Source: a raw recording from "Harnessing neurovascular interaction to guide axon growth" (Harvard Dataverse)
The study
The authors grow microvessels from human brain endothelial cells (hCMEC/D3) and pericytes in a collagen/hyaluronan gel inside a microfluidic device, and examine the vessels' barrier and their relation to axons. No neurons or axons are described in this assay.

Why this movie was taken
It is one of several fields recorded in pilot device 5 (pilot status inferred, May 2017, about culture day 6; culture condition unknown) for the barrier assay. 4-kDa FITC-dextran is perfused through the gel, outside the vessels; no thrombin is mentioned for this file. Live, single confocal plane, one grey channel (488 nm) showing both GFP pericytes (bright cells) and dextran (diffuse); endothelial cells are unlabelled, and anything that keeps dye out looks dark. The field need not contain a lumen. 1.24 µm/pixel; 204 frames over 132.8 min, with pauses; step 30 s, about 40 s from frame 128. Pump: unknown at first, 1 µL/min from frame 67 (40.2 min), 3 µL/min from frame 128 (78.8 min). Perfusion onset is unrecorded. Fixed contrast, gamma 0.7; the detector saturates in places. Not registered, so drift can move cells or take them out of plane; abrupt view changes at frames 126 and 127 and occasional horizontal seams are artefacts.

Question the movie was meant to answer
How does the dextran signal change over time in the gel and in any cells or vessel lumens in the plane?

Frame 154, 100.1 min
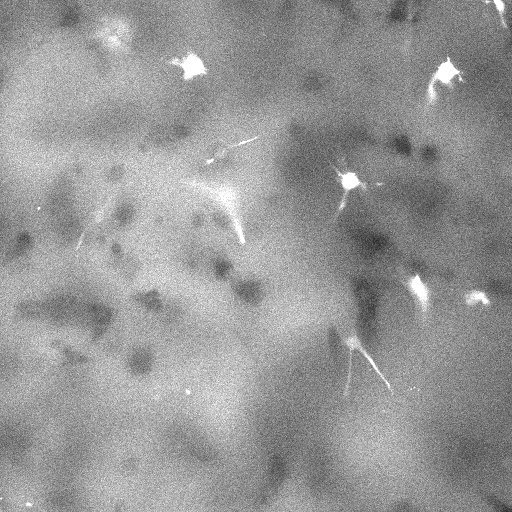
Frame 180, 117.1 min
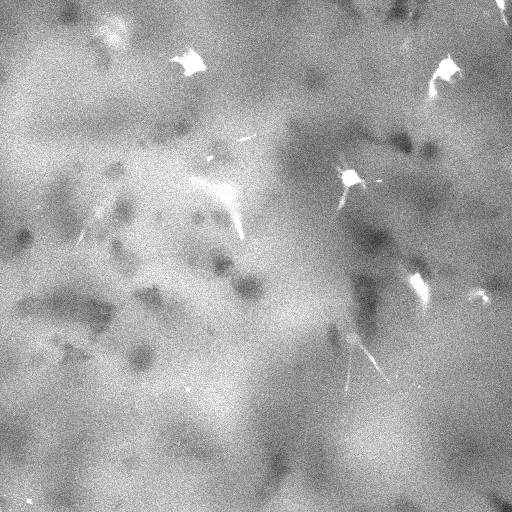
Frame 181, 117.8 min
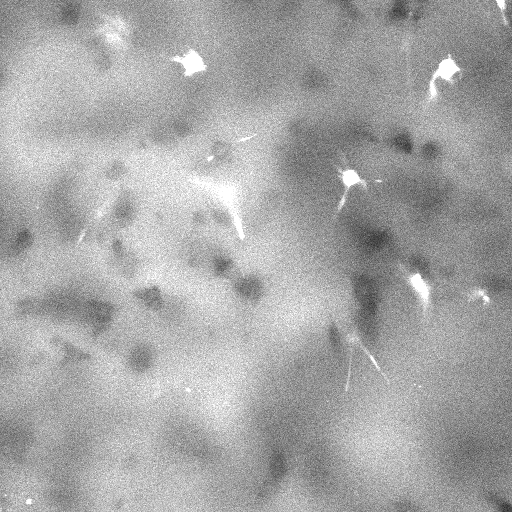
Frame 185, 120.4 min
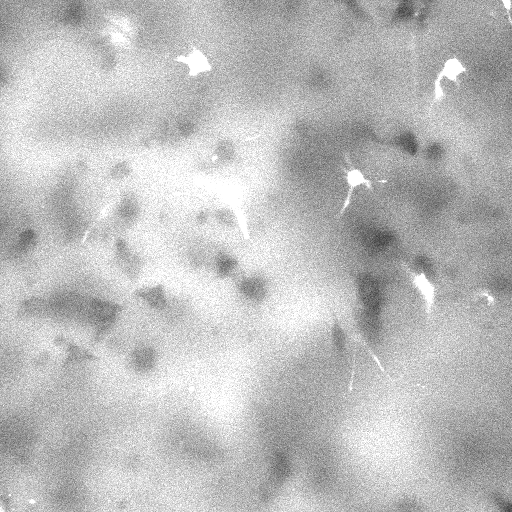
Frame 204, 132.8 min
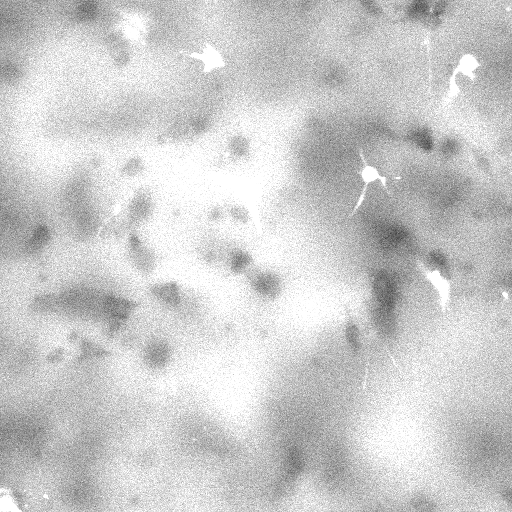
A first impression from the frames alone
A late dextran surge crosses the gel faster than diffusion, long after the last recorded pump change. Frames: after more than an hour of slow, smooth loading, the matrix brightens abruptly between frames 181 and 186, the source-to-far gradient almost vanishes, and the level then holds. The notes measure an 18-24% gain in under three minutes, staggered across the field and offset between fields of the device. Knowledge: a 4-kDa dextran diffuses only about 100-150 µm in a minute, against a field about 630 µm wide. Inference: fluid flow, or dye arriving from above or below the plane, took over from diffusion. An upstream blockage clearing, a gel-wall gap opening or an inlet change could cause it. A barrier assay that assumes steady diffusive loading would misread this step.

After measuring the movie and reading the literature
Late dye wave flows through gel, not diffusion
About two hours into the recording a wave of fluorescent dye crossed all four examined fields of one device faster than diffusion allows, as the cells shifted sideways, so fluid had probably begun to push through or past the gel; dark shapes brightened in step with it, so a leak calculation made then would mislead.

What cannot be tested comes first. There is no pump log, pressure trace, stage position or z-stack, so the trigger, and whether fluid went through the gel or past it, stay open. All evidence is one event in one device.

The observation holds. After more than an hour of slow loading, the gel in the main field brightened by a third in six minutes, then levelled off (116.6-122.4 min). The source-to-far gradient shrank (corner ratio 1.64 to 1.34) but did not nearly vanish.

This is dye, not the instrument. Photon-noise statistics show no lasting change. In two fields the gel more than doubled while GFP contrast did not rise, and two fields brightened six minutes after the others.

In 4 of 4 fields the rise is an ordered front. Three run mainly rightwards and one (field 13) diagonally down-right, at apparent speeds of 2.7-9.1 um/s. Driven by the signal at each upstream edge, diffusion at 150 um2/s failed in 4 of 4 fields, while flow at 2.5-9 um/s fitted all four. Diffusion alone needed a coefficient at least 25 times too large; in field 13 that unrealistic model fitted slightly better than the flow fit, which may point to dye supplied from outside the plane. The paper's culture flow of 3 um/s makes such speeds ordinary.

Cells moved rightwards in 4 of 4 fields, first seen at 116.6-117.3 min, before the main dye rise in fields 15 and 18. Movement before dye is what a pressure step in a soft gel would give, but that is an inference. Within-field displacement rejects rigid rotation in 2 of 4 fields; the other two moved almost rigidly. Stage jitter is visible, a slow drift and mild quickening of loading began by 111 min, and a larger movement at 126-132 min brought no second surge in the two early fields. A touched or re-plumbed device could explain both movement and flow. Onset at a file break favours intervention; the absence of faster loading after the nominal 1 to 3 uL/min step leaves a cleared blockage possible.

For the assay, 13 dark objects in field 02 kept a median 0.55 ratio to nearby gel through the surge while a simple filling index rose 9- to 13-fold. The likely reason is out-of-plane haze; the objects are not proven lumens. A rate-based permeability taken during such loading could be inflated without barrier change.

The passages read in the source do not describe this. The nearest opened paper, PMC8969162, already reads flow from moving dye with an advection-diffusion model. What remains is a well-measured single instance, useful as a warning.

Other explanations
1. Flow past the gel (gap above, below or beside the plane) with short-range entry or haze: about 40%, a sub-form of advection. For: fast apparent speeds in 02/13, field 13's fit with very large effective D, dark shapes tracking the gel. Against: 15/18 have ordered fronts at ordinary interstitial speed. A 1-D in-plane model cannot exclude it.
2. Operator or pump intervention at 116.6 min as trigger: about 55%. For: file break coincides. Against: no log in the record.
3. Spontaneous clearing of a blockage or seal as trigger: about 25%. For: the nominal 1 to 3 uL/min step gave no faster loading (3.1 to 2.7e-3/min in 02; 1.7 to 1.4e-3 in 13).
4. Stronger dye arriving after tubing dead volume (3 uL/min x 38 min = 114 uL): about 15-20%. Does not by itself explain the movement.
5. Plain stage or device movement, unrelated to gel strain: about 40% for the DISPLACEMENT, not for the dye. A rigid rotation needs bottom-top dx to equal minus right-left dy. Field 13: 2.12+-0.35 against 0.15+-0.27 px; field 02: -1.19+-0.24 against 0.19+-0.08. These reject rotation (controls 0.2 px or less). Fields 15 and 18 are nearly rigid (0.3 px or less). Tilt, depth change, line-scan distortion or dye-edge bias in cross-correlation could mimic shear. A touched device could both move and start flow.
6. Gain, laser or display change: <2%.
7. Focus drift to a brighter plane: <5%; the same structures stay in view.
8. In-gel diffusion with an ordinary D: <3%.

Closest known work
Nearest: PMC8969162 (opened, passages). Same: interstitial flow velocity obtained from a moving dye signal with a 1-D advection-diffusion equation. Differs: mouse aortic wall under deliberate pressure, not an unplanned switch in a barrier-assay gel.
PMC10539030 (opened, passages): FITC-dextran FRAP in collagen under set pressure, flow 1 to >20 um/s. Same: material class, tracer and speeds. Differs: controlled flow.
PMC6379421 (source, opened in passages): 3 um/s culture flow, 2 uL/min dextran; no surge.
PMC6172138 (not opened, abstract only): diffusion versus pressure-driven transport in PEG hydrogels.
Left as new: only this instance, with a 13-object dark/gel comparison during a sudden loading change. The physics is not new.

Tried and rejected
Gain or laser change (noise, GFP contrast, unequal block gain). Saturation as cause of the plateau: unsaturated blocks plateau too, and saturated blocks were excluded from fronts. Pure diffusion. Rigid rotation: rejected in 2 of 4 fields, not in 15/18. Surge at the nominal 1 to 3 uL/min step: none. Dark objects lagging the gel: none. PROCESSING: gamma inversion, block medians, registration and frame averaging cannot create staggered 6-min delays seen in raw field medians; single-plane imaging can hide out-of-plane supply; joining files across pauses places the onset at a file break, but the rise runs over many consecutive frames within files. First displacement script failed, replaced. Eight literature searches (16-19, 23, 24, 27, 28) returned no equivalent switch by title or abstract.

